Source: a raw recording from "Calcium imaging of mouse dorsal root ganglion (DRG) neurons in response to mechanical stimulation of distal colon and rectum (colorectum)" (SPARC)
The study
The authors image dorsal root ganglia (DRG) still connected to the mouse colorectum ex vivo, to characterise how colorectal sensory neurons respond to mechanical and chemical stimuli and where they lie in thoracolumbar and lumbosacral ganglia.

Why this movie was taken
It is one of many recordings across ganglia, animals and stimuli, not chosen for what it shows. It films the L1 DRG of mouse 20200611 (male, 20 weeks, zymosan group; treatment not explained). VGLUT2 sensory neurons express GCaMP6f, brighter when calcium rises; only a small share of a ganglion's neurons serve the colon. The stimulus, inferred from the file name, is probably graded colorectal distension (15 to 60 mmHg); onset times are not recorded. Top: widefield fluorescence, reduced in size. Bottom: the same field aligned, showing each spot's rise over baseline relative to its surroundings (black none, white 4%), lightly smoothed in space and time. It hides field-wide changes; focus shifts, movement or debris can light it up, and rings or crescents when tissue shifts are probably dust. 175 frames, 0 to 34.8 s (about 0.2 s apart), keep one in 12 of 2100, so brief events can be missed. The record's frame rate and pixel size do not fit this file; scale unknown.

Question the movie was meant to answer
Do any neurons in this ganglion change calcium during the recording, and if so which, when and for how long?

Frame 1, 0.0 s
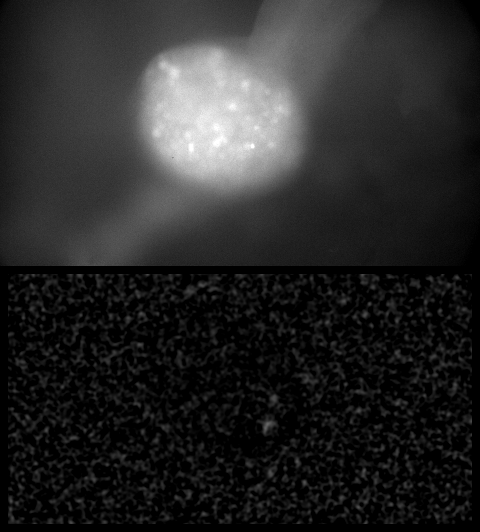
The L1 dorsal root ganglion holds the cell bodies of sensory neurons, each with one axon that splits into a peripheral branch to skin, muscle or viscera and a central branch to the spinal cord. Here the ganglion is a bright, rounded body between two paler nerve trunks; the frame does not show which leads to the cord. Colonic afferents reach thoracolumbar ganglia mainly through the splanchnic nerves. In such neurons, stretch of the gut wall opens mechanically gated channels in the endings, and spikes travelling centrally can also invade the soma, where voltage-gated channels admit calcium that GCaMP6f reports. The probable distension therefore tests which few somata serve the colon and respond to stretch.

Most of the ganglion appears quiet now. Several dozen somata stand out from a diffuse glow, but their steady brightness probably reflects reporter level, resting calcium and depth, not firing. In the relative-change map the ganglion is mostly at background, except for one weak soma-sized spot on the side away from the thinner trunk, with a fainter one nearby. These could be neurons with slightly raised calcium, spontaneous or left from earlier activity, or bright somata slightly displaced or refocused. One frame cannot decide, and a ganglion-wide calcium change would be hidden in this map.

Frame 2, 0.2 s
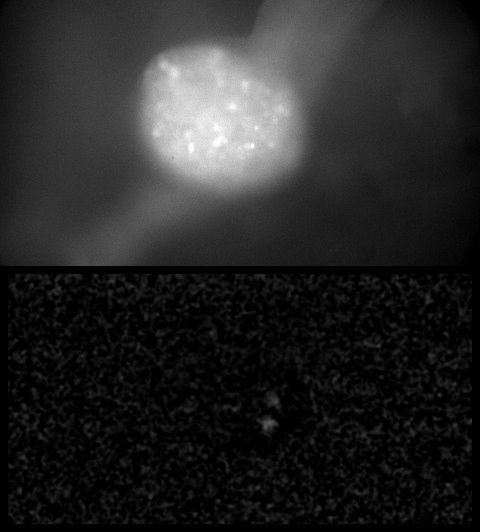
The same two sites in the ganglion stay slightly above baseline, and no other neuron has clearly joined them. The stronger spot is about as bright as before, while its fainter neighbour looks broader and easier to see. Because both persist as the surrounding grain changes, they are unlikely to be random noise. The neighbour's gain is small, though, and the background grain has also weakened, so it may reflect the map's smoothing over time rather than new calcium entry.

If these are neurons, a lasting signal over 0.2 s fits slow calcium clearance: in somata, GCaMP6f typically takes several tenths of a second or longer to dim after spikes, as pumps and mitochondria remove calcium. Continued low-rate firing would look the same. Two adjacent somata could be active independently, but a small local tilt or focus shift could also brighten both. Nothing here yet marks a response to distension.

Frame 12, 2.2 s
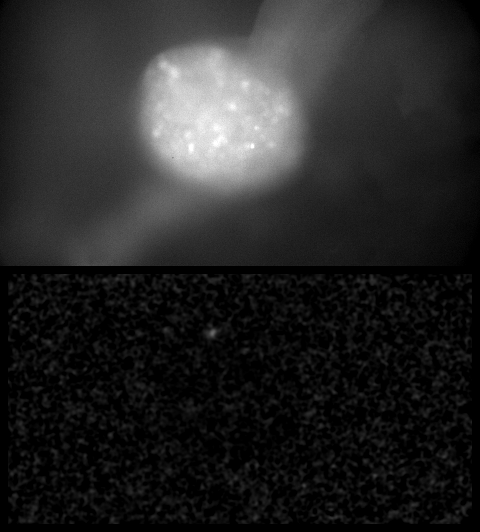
A third neuron, near the ganglion's edge and not far from the base of the wider trunk, is probably gaining calcium while the first two return to baseline. The fainter of the original pair fades first, within about a second, and its partner lingers weakly before it is lost by about 2.2 s. That decline fits calcium being pumped out after activity before or at the start of the recording, and makes sustained firing in those cells less likely.

The new soma-sized spot is faintly raised from the first frames, then climbs from about 0.8 s and has more than doubled by 2.2 s. A single spike would give a quick rise and then decay, so a climb over a second or more suggests repeated spikes adding calcium faster than it is cleared, though the map's time smoothing also slows the apparent onset. A local tilt or refocus could still contribute, but neighbouring somata do not brighten with it. Without a known onset, this could be distension-evoked or spontaneous firing.

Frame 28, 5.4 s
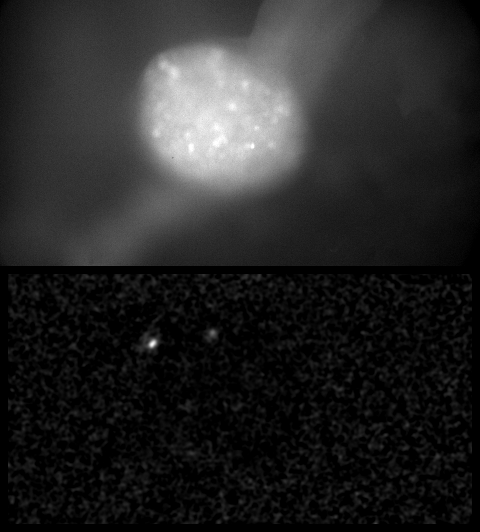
Two more neurons fire in this interval. The first, at the margin between the bright cluster and the third neuron, takes up calcium within about 0.4 s, peaks at 3.2 s as brightly as the third neuron, and loses most of it by 4.2 s. A fast rise and roughly one-second decay fit one or a few spikes: in colorectal afferent somata, GCaMP6f usually returns to baseline within 1 to 2 s of a spike (PMC6513768).

The second gives the clearest response so far. Its soma, at the margin on the other side of the cluster and away from both trunks, is at background at 4.0 s, climbs until 4.8 s, nearly levels off, then climbs again to near the top of the 4% scale by 5.4 s. This two-step rise over about 1.4 s fits a spike train outpacing calcium clearance, denser in its second part. The soft halo around it is probably light scattered by tissue. Tilt at the ganglion's edge could add to the signal, but would more likely light up a crescent than a compact spot.

The third neuron has stayed raised for about 3 s and at 5.4 s is as bright as at 2.2 s. That outlasts the decay after one spike, so continued low-rate firing is likely. The staggered onsets could reflect different stretch thresholds or independent spontaneous activity.

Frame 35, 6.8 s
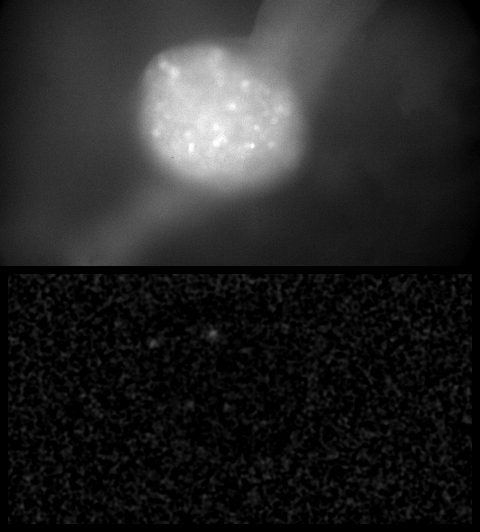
The strongly active neuron at the ganglion's margin has stopped firing, or nearly so, and is clearing its calcium. Its soma is brightest around 5.6 to 5.8 s, still bright at 6.0 s, less than half as bright by 6.4 s and about a quarter of its peak at 6.8 s. Most of the fall takes about a second, which fits GCaMP6f dimming as pumps and mitochondria remove calcium once spikes end. The rise and fall together last nearly 3 s, so this was probably a short burst. If distension drove it, the ending could reflect adaptation or falling pressure; a spontaneous burst would look the same. The halo fades with the soma, as scattered light should.

The third neuron does not follow this decline. It stays weakly raised and is now the brighter of the two, with small dips near the noise level. After more than 4 s, continued low-rate firing still fits best, although slow focus drift is possible. The two cells' different time courses argue against one shared tissue movement.

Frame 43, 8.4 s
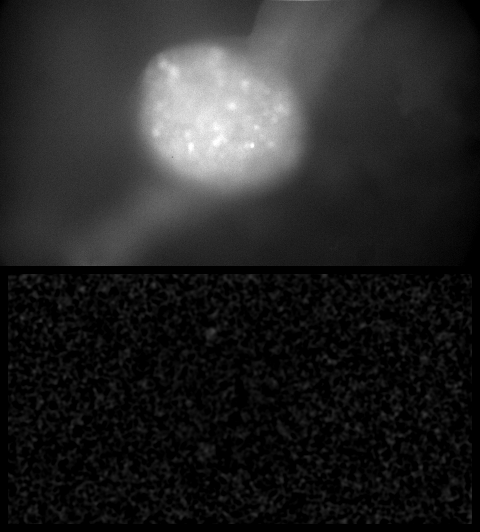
The marginal neuron that fired the strong burst is nearly at baseline by 7.2 s, reaches it by about 7.6 s and stays there through 8.4 s. Its calcium has been cleared and no second burst has followed, which supports a brief, self-ending discharge.

The third neuron, near the wider trunk, is still raised but slowly losing calcium. Its soma is clear at 7.0 to 7.4 s, then about a third weaker and less sharply defined by 8.2 to 8.4 s. A fall spread over more than a second, after about 7 s of elevation, is slower than the other cell's decline. That probably reflects falling spike rate rather than an abrupt stop, as in a slowly adapting afferent, though slow defocus could also blur and dim it.

A faint, diffuse patch appears at 8.2 to 8.4 s near the ganglion's opposite margin, close to the thinner trunk's base. It could be a deeper neuron beginning to take up calcium, but it is barely above the background grain and not yet a response.

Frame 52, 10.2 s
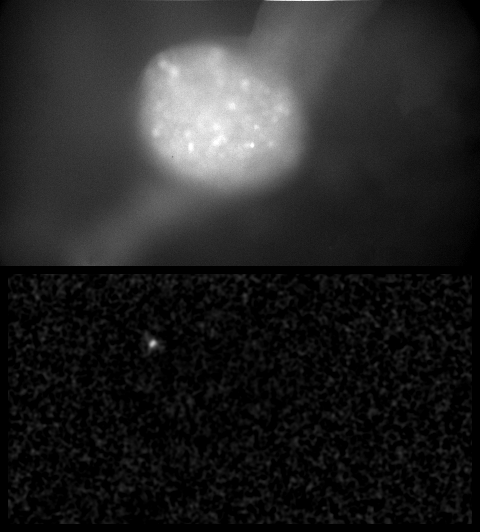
The neuron at the ganglion's margin, beside the bright cluster, appears to be firing again. Its soma is at background through 9.2 s, faint at 9.6 s, little changed at 10.0 s, then sharply brighter by 10.2 s, with the same scattered-light halo. That stepwise rise suggests a few spikes followed by a denser burst that adds calcium faster than it is cleared. It begins about 5 s after the first onset, so the earlier discharge was one of at least two. Repeated bursts could follow rhythmic colonic contractions or pressure steps, or come from the neuron's own excitability; the frames cannot separate these. Recurring local movement remains possible, but the bright neighbours do not light up with it.

The third neuron, near the wider trunk, keeps fading, to well under half its earlier level by 10.2 s, where it is hard to see by eye but still measurably above the ganglion's grain. This gradual loss, after about 10 s of elevation, fits dwindling spikes, though slow drift could mimic it. The diffuse patch by the thinner trunk is gone by 8.8 s and was probably noise.

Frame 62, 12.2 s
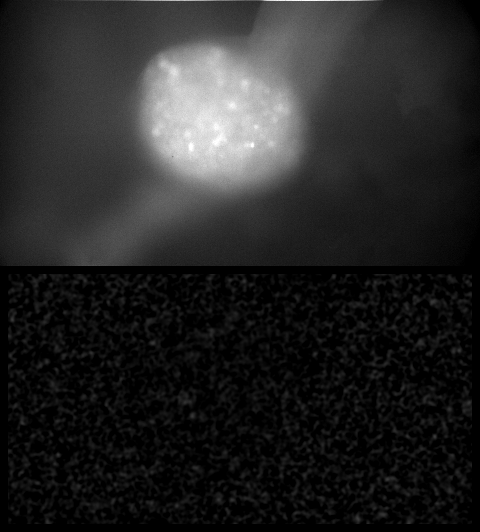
The marginal neuron completes its second burst and clears the calcium. Its soma brightens to 10.6 s, drops sharply from 10.8 to 11.4 s, is weak by 11.8 s and is near baseline by 12.2 s. A fast fall with a fading tail is what GCaMP6f should show once spikes stop and pumps and mitochondria remove calcium. Both bursts exceed the map's ceiling, but in the fluorescence itself each peaks about 6% above its surroundings.

This burst also lasts about as long as the first, the peaks are about 5 s apart, and each climbs in two steps. The similarity suggests a repeating drive, such as colonic contraction or the cell's own excitability, but two events cannot establish a rhythm. The halo is lopsided at the peak, extending toward the margin, so slight local movement may add to the signal; the compact soma still dominates.

The third neuron stays slightly raised, at less than half its earlier level. A faint patch inside the ganglion at 12.2 s lies where a fixed ring from the optics sits, so it is probably not calcium.

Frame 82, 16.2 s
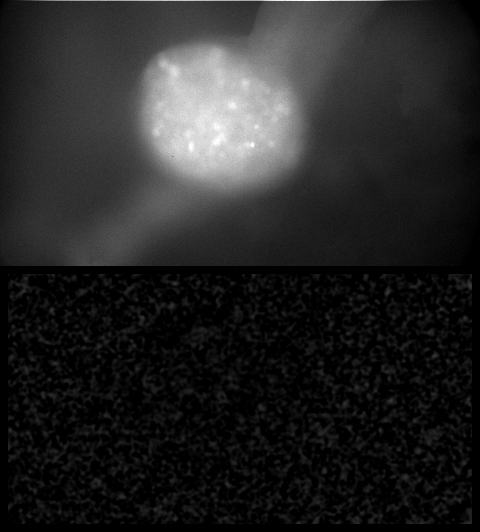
The marginal neuron stays silent, and its earlier bursts now look less like a regular rhythm. With peaks about 5 s apart, a third discharge would have been near its peak around 15.6 s, yet the soma remains at background from about 13 through 16.2 s. A burst of the earlier size, lasting about 3 s, would have been hard to miss. The drive may be irregular or may have ended, or the neuron may be less excitable after firing; without a pressure record, these cannot be separated.

The third neuron, near the wider trunk, has not fully returned to baseline. Its weak elevation rises at 12.8 s and again from 14.2 to 15.0 s, with only partial falls between, then declines through 16.2 s. Its return at one place suggests occasional spikes on top of slow calcium clearance. These changes are only a few tenths of a percent, and slow refocusing shifts some other somata nearly as much, so this late tail is less certain than the earlier rise. Otherwise, no neuron shows a clear local calcium response.

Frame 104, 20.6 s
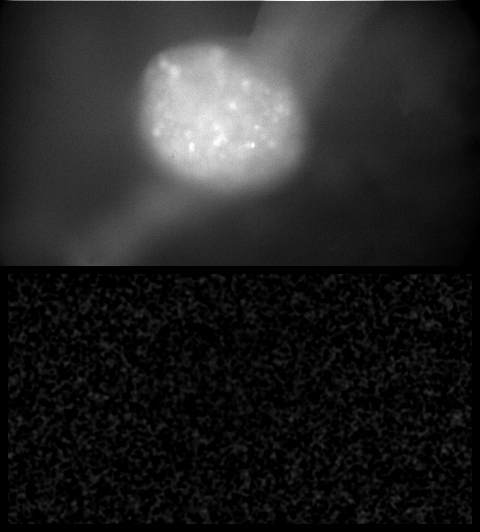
The ganglion's neurons show no new local calcium response from 16.2 to 20.6 s. The marginal neuron that burst twice has now been at baseline for about 8 s, longer than the roughly 5 s between its peaks, so its drive has probably paused or ended, or the cell has become less excitable. A burst like the earlier ones, lasting about 3 s, would have been seen, though a single spike could be missed.

The third neuron, near the wider trunk, loses the last of its elevation by about 18.2 s and then stays quiet. Its signal has taken roughly 12 s to decline from its brightest level, far longer than calcium clearance after one spike, so its firing probably dwindled. The ganglion shifts slightly at 18 s, so the exact end may be partly optical.

The silence carries some weight because the map's grain is, if anything, weaker over the bright ganglion than around it, so a modest response should stand out. If the colon is still distended after 18 s, no neuron here is visibly signalling sustained stretch, but without pressure times this could equally be a rest between steps.

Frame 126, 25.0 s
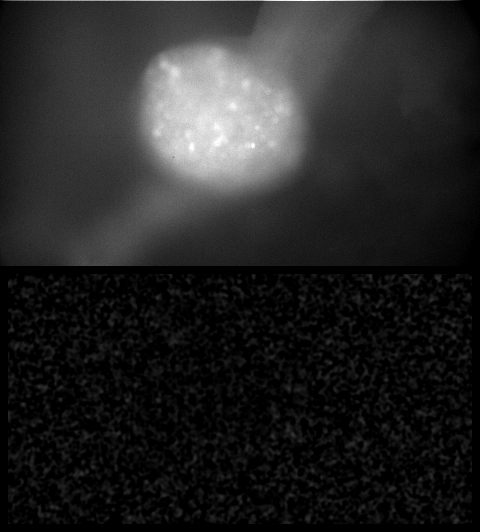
The ganglion's neurons remain without a clear local calcium response from 20.6 to 25.0 s, extending the silence to almost 9 s. The marginal neuron has been at baseline for nearly 13 s, much longer than the gap between its two bursts, so those bursts now look more like a limited episode than part of an ongoing rhythm. The third neuron, near the wider trunk, also shows no rise.

By 25.0 s a faint, diffuse patch lies on the bright cluster. It is only just above the grain and follows a small, abrupt shift of the ganglion at about 24.4 s, so refocusing of these bright somata is at least as likely as calcium entry. The raw view shows no obvious brightening of the whole ganglion either, which makes a large shared calcium rise unlikely, though a small one could be missed.

The simplest reading is that these somata are receiving few or no spikes. Whether the stimulus has ended, the endings have adapted or the drive was spontaneous remains open.

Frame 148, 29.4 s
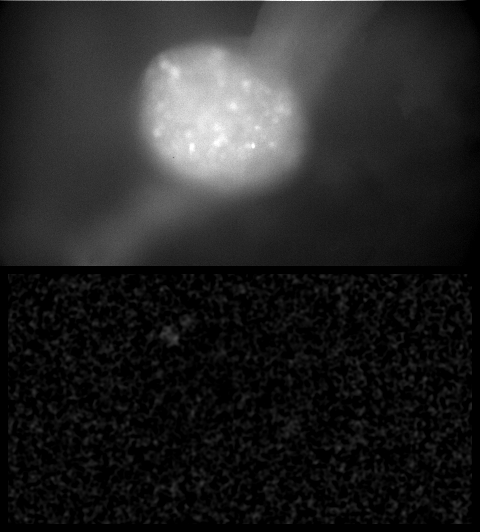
The quiet period ends when the small marginal neuron that fired once at 3.2 s fires twice more. Its soma lies between the bright cluster and the third neuron's site, about a quarter of the ganglion's width from the neuron that burst twice, which stays silent. It lights up by 25.6 s, peaks at 25.8 s, fades by 26.4 s and is near background by 27.2 s; it then rises again, peaks higher at 28.2 s and is faint by 29.4 s. Each rise takes about 0.4 s and half is lost in roughly another 0.6 s, which fits one or a few spikes followed by clearance. All its events are similar in size and well below the other neuron's bursts, so fewer spikes are likely, or the soma lies deeper.

At the bright cluster, a broader patch grows slowly from about 25 s and is stronger by 29.4 s, over two neighbouring bright somata. Slow firing could produce this. However, a bright soma farther along the same margin also begins to brighten faintly, and the ganglion is drifting, so refocusing is at least as likely. The small neuron's sharp transients do not follow that drift. Whether distension drives it is unknown.

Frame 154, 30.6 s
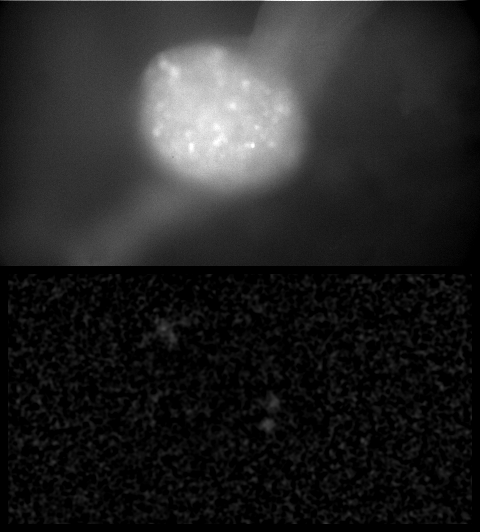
The two neighbouring neurons that were raised when the recording began are taking up calcium again, in the half of the ganglion away from the thinner trunk and well apart from the bright cluster. The fainter of the original pair leads, climbing slowly from about 29.6 s. Its partner rises steeply from 30.4 s and is already the brighter by 30.6 s. Their different onsets and slopes fit spike trains starting at different times, and make it unlikely that one cell's light merely scatters onto the other. The ganglion's drift reverses at about 29.6 s, so slight tilt could add to the signal. But in a second recording of this ganglion under the same kind of stimulus, the same two sites brighten together more than twice as strongly, so they are very probably responsive neurons.

At the bright cluster, the patch stays raised and now spreads toward the margin, over a second bright soma. That soma may be becoming active, or both may still be coming into focus. The small neuron that fired at 25.8 and 28.2 s is only slightly above background, so its discharge has waned.

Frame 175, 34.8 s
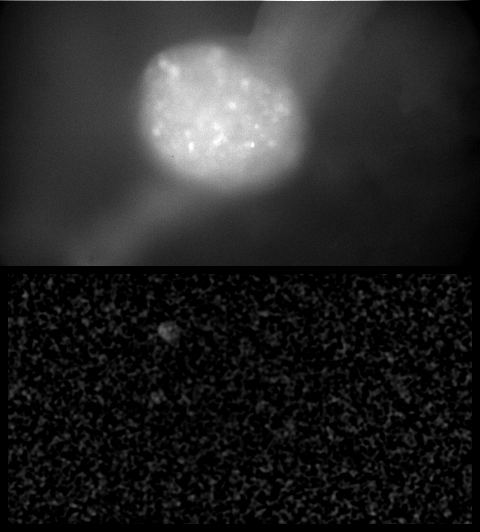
The recurring pair of neurons finishes its calcium rise and clears it. The steeper cell peaks at 30.8 s, has lost about half by 32.2 s and is at baseline by 33.0 s. Its partner peaks at 31.2 s, falls quickly at first and then lingers weakly until about 33.6 s. That fits clearance after short spike trains, with a few later spikes or slower clearance in the partner. The ganglion does not move back as they dim, which argues against tilt as the main cause. Two neighbours rising together twice suggest a shared drive, such as overlapping receptive fields in the gut.

The bright cluster does not follow them. Its patch keeps growing slowly and covers both clustered somata to 34.8 s. Prolonged firing is possible, but a bright soma farther along the same margin, and even a site on a fixed optical ring, brighten on nearly the same slow course. Gradual refocusing is therefore the likelier explanation. The stronger grain at 34.8 s is probably a smoothing effect, not ganglion-wide activity.

The recording thus shows five neurons with probable calcium responses, brief or prolonged, but cannot establish that distension drove them.

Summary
Sensory neurons in the L1 ganglion send axons to the periphery and the spinal cord. Spikes that invade the soma open calcium channels, GCaMP6f brightens, and pumps and mitochondria then clear the calcium. Most somata stayed at baseline, and five probably responded at different times. A neighbouring pair, already raised at 0 s, faded by about 2.2 s and rose again from about 30 to 33 s. A neuron near the wider trunk climbed from about 0.8 s, stayed near its peak until about 7 s, then declined slowly to baseline by about 18 s, which fits dwindling low-rate firing. A neuron at the margin, beside the bright cluster, gave two strong rises, from about 4.2 to 7.2 s and 9.4 to 12.4 s, most simply two spike bursts, and then stayed silent. A separate, smaller responder on the other side of the cluster gave brief rises at 3.2, 25.8 and 28.2 s. No new clear response appeared from about 16 to 25 s. The bright cluster brightened slowly from about 25 s to the end.

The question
Largely answered for which neurons and when. The marginal neuron very probably changes calcium, peaking near 5.7 and 10.6 s for about 3 s each. The small neuron beside it is also very probable, with three transients of 1 to 2 s. The pair is probable: the same two sites recur here and respond together in two other recordings of this ganglion. The neuron near the wider trunk is probable, clearly raised for about 9 s and weakly to 18 s; that tail is less certain. The cluster is doubtful, because other bright somata brighten on the same slow course, as refocusing would cause. Frames at 5.4, 29.4 and 30.6 s show responders; 20.6 s shows the quiet. Stimulus times are missing, so distension cannot be credited. The frame rate is uncertain: at the 100 frames per second this kind of preparation was published with (PMC6513768), all times would shrink to 60%. Brief events or ganglion-wide changes could be missed.

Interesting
1. The marginal neuron bursts twice, each time in two steps, then stays silent while a different neuron nearby fires later. Colonic contractions, pressure steps or the cell's own excitability could drive this. I am confident of the bursts and of the separate identities, not of the cause. Recording colonic pressure simultaneously, then repeating after blocking contraction with nifedipine at the gut only, would separate these.

2. Two neurons active together have different time courses: one brief and strong, the other weak and lasting many seconds, far beyond the 1 to 2 s GCaMP6f usually needs to recover in these somata (PMC6513768). They could be rapidly and slowly adapting afferents, or differ only in calcium clearance or depth. My confidence is moderate for the difference, low for the classes. Repeated distension steps with recording of spikes from the same somata would test this.

3. The neighbouring pair rises together at the start and near the end, and again in a second probable distension recording and a mucosal shear recording of this ganglion. Overlapping receptive fields, perhaps sensitive to both stretch and shear, are the simplest cause. In mouse DRG after colonic inflammation, direct neuron-to-neuron coupling rose from 0.7% to 12.1% of neurons (PMC4602093), so coupling is possible; the different onsets here do not exclude either. I am confident of the co-activation, not of the cause. Stimulating one soma with and without the gap-junction blocker carbenoxolone would test it.

